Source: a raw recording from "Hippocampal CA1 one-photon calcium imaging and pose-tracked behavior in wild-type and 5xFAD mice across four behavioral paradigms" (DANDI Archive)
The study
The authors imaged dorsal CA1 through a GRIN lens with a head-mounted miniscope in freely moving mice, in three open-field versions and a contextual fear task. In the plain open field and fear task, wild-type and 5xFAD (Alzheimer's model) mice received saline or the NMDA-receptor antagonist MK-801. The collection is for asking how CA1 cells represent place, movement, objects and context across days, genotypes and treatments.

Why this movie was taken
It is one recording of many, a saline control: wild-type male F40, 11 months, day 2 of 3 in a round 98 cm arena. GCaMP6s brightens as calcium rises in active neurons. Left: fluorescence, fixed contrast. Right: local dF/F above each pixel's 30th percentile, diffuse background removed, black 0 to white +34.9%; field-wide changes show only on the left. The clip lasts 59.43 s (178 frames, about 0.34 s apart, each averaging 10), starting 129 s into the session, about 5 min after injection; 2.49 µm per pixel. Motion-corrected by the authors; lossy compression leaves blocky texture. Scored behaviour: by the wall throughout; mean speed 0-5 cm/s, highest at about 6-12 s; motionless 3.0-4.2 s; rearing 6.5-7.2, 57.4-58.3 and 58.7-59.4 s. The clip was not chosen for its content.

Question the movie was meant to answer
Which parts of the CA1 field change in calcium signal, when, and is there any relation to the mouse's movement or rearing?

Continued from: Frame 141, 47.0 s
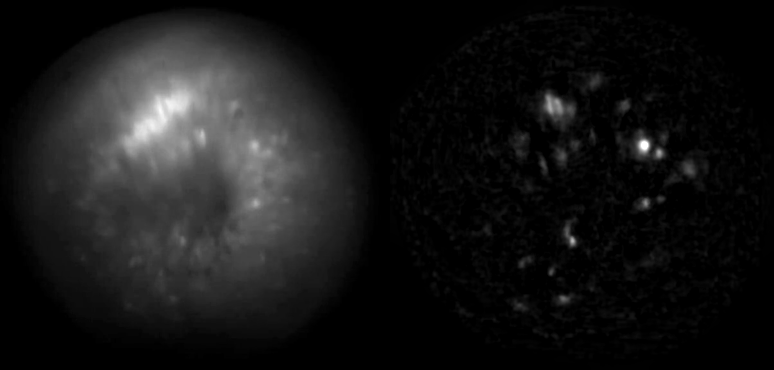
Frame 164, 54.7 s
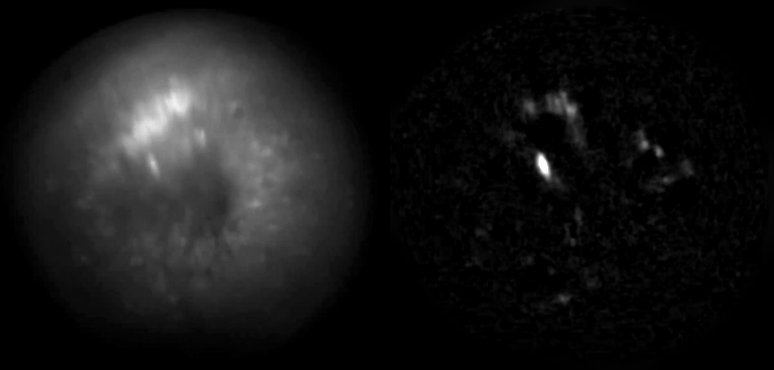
CA1 is shifting its strongest activity from the right-hand group to one thin cell on the left, as most other active cells clear calcium. This is the thin upper-left source that was active at 0 s and again near 43 s. It had faded to a low level by 47.0 s, jumps between 47.7 and 48.3 s to the dF/F ceiling, dims through 52.4 s, then climbs again to its largest by about 54.4 s, also brightening in raw fluorescence. Two rises with a partial decline between them suggest separate burst series. Its unchanging, sharply bounded shape over repeated episodes favours a lens-stretched cell body over a dendrite.

The inner upper-right cell fades gradually from 48.3 s, as do the central streak and most lower sources. A right-hand source appears by 49.0 s, peaks near 50.5 s, spreads into a diffuse patch by 52.0 s, then fades, probably as neighbours or neuropil join. From 51.0 s, activity extends beside the upper source, forming an arch by 54.7 s. Raw fluorescence across the field is near its quiet level then, so the arch is not part of a shared rise, though background subtraction could shape the gap inside it.

The thin cell's second rise, from 52.7 s, precedes the rearing scored at 57.4 s, so rearing did not trigger it.

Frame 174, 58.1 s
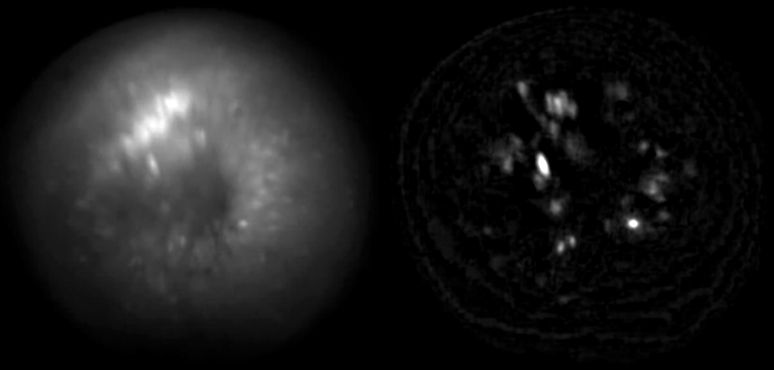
CA1 first lets calcium fall, then recruits a small group just before the mouse rears and a wider one during the rear. Through 56.4 s the thin left cell's saturated core shrinks and the arch loses its right limb. At 56.1-56.4 s a compact cell at the lower right of the dark centre switches on, reaching the dF/F ceiling by 57.1 s and brightening in raw fluorescence, probably through a burst series. A small central-lower source rises with it, and the thin cell grows again to 57.8 s.

These onsets precede the rear scored from 57.4 s by about a second, so rearing did not cause them, though preparatory movement could contribute. From 57.8 to 58.1 s, four sources rise together: a small neighbour of the central-lower source, the blurred central source, a right-hand patch and an upper-right patch. The same four places rose together at 6.7-7.1 s, within about 0.7 s of the first scored rear, and were weak through most of the time between. CA1 therefore appears to re-recruit a group at the second rear, through rearing itself, movement or a shared location.

Raw fluorescence across the field climbs to about 11% above its quiet level without a sideways shift, so diffuse calcium may add to the broad patches at the upper left and centre; the compact neighbour is clearly a cell.

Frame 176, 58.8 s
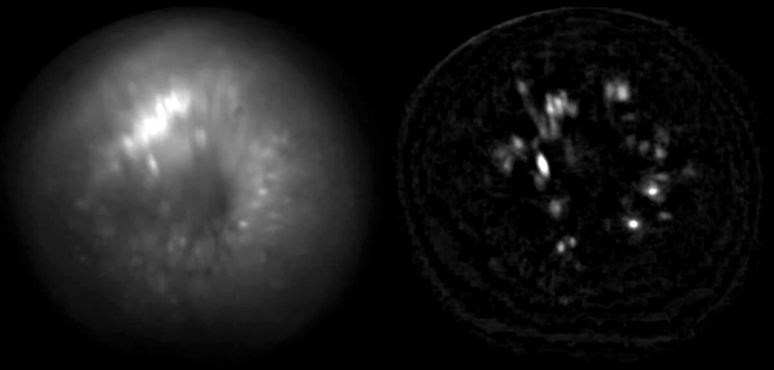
CA1 is strengthening the group recruited at the rear, as diffuse activity resolves into distinct cellular signals. The broad right-hand patch gains a small bright core by 58.4 s and condenses into a compact peak near the dF/F ceiling by 58.8 s, also brightening in raw fluorescence. One cell there is probably bursting, in the same place as the small right-hand cell that rose at the first rear; the halo-then-core sequence resembles the mid-right cell's earlier episodes. The upper-right patch meanwhile brightens steadily and separates into two adjoining sources, probably neighbouring cells.

Raw fluorescence across the field climbs sharply at the same time, to about 19% above its quiet level, so diffuse calcium and single cells are rising together, as they did from 6 s. The compact peaks stand above this shared signal, while the thin left cell and the compact cell below the right-hand peak shrink slightly, consistent with firing no longer outpacing calcium clearance.

These rises begin during the first rear of this pair (57.4-58.3 s) and continue through the gap before the next at 58.7 s, so that later rear did not start them. A link to the 57.4 s rear is supported by the same cells' rise near 6.5 s, but two episodes are few.

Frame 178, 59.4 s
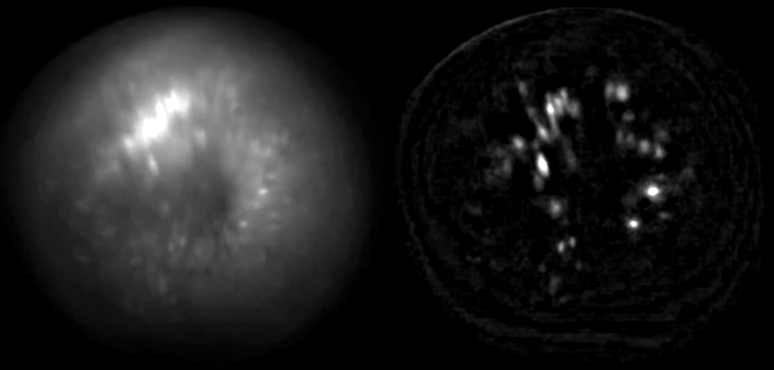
CA1 is driving one right-hand cell harder during the last rear while neighbours join and other cells clear calcium. The core at the middle of the former diffuse patch enlarges at the dF/F ceiling through 59.4 s and brightens in raw fluorescence, so this cell is probably still bursting. By 59.4 s, calcium also rises in a small cluster between it and the upper-right pair. Below the upper source, the strand's lower end forms a compact bright spot while its upper end dims, so a cell probably contributes there.

Raw fluorescence across the field reaches about 22% above its quiet level, a second large field-wide rise after the one at 6-12 s. The compact cell below the right-hand peak and the central-lower pair still fade slightly and the thin left cell shrinks a little, so local changes differ from the shared signal.

The right-hand rise began before this rear, though the cluster overlaps it. Across the clip, CA1 activity passes among scattered, often reused cells with or without fast movement or rearing. Two relations do emerge: field-wide fluorescence is highest around the fastest stretch and rises again at the end, and one small group rises near the start of both rearing episodes. Two episodes a minute apart cannot establish a cause, and place remains untested.

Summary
Dorsal CA1 holds most pyramidal cells quiet while small, scattered sets fire. Bursts let calcium in quickly, and GCaMP6s then fades over seconds as cells clear it, so each frame mixes present firing with recent history; most compact sources here took five to six seconds to halve. Activity passed continually among cells around a dim centre, on top of a diffuse signal that rose and fell across the whole field. That signal climbed from 5.7 s to about a quarter above its quiet level at 10.4 s, returned by 18.5 s, and rose again near 37 s (15%) and 59 s (22%). Lower cells dominated at 0 s, and recruitment widened from 5 to 12 s. One mid-right cell reached the display ceiling by 9.7-10.1 s and faded after 12 s. The upper-central cell took over at 19.8 s and stayed near the ceiling until about 30 s. The mid-right cell returned at 37.3 s, an inner upper-right cell peaked near 42 and 47 s, and a thin left cell, already active at 0 and 43 s, was strong from 48.3 s. Right-hand cells joined from 56.4 to 59.4 s. Reuse was common: several cells bright at 0 s fired again later.

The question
The movie answers this partly. Compact sources in the upper, right-hand, left and lower field changed at different times, as 0.0, 12.1, 26.5, 44.3 and 59.4 s show. The field-wide signal does follow movement: averaged over 2 s it correlated with speed (r about 0.7), was highest in the fastest stretch and rose modestly at 36-38 s, the next fastest. Background in one-photon imaging comes largely from cells outside the focal plane (PMC7842953), so this is probably shared calcium; no sideways shift of the tissue explains it, but focus or illumination changes are not fully excluded. Single cells relate less simply: strong onsets also came at low speed without rearing (16.1, 19.8, 48.3 s), so neither is required. For rearing, four sources rose together within about 0.7 s of the rears scored from 6.5 and 57.4 s and were weak through most of the time between, a suggestive link. Other cells rose before each rear. Two episodes, simultaneous field-wide rises and unknown position leave the cause open.

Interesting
1. The same four sources (a small right-hand cell, an upper-right patch, a blurred central source and a small lower cell) rose at both rearing episodes but not strongly during the 36 s field-wide rise. In rats, dorsal hippocampal activity during rearing is needed for spatial memory (PMC10105745), so a rearing-related group is plausible; a shared wall location is an alternative. I am confident of the repeat and unsure of its cause. Aligning all rears in the session, with position, would test it.

2. The upper-central cell stayed near the ceiling for about ten seconds (19.8-30 s). Beneath the ceiling its raw signal fell steadily from about 21 s, but less than half by 34 s, much slower than other cells. The mouse may have lingered in its place field, or it may have fired persistently at a falling rate. Deconvolved activity could be compared with tracked position.

3. A broad glow came before a compact peak in the mid-right cell (9-10 and 37 s) and in another right-hand cell (58 s), each time during a field-wide rise. Local neuropil or deeper neighbours may activate first, or the first bursts may simply look blurred. I am moderately sure of the sequence and unsure of its source. Source separation on the full-rate data, or two-photon imaging, could test it.

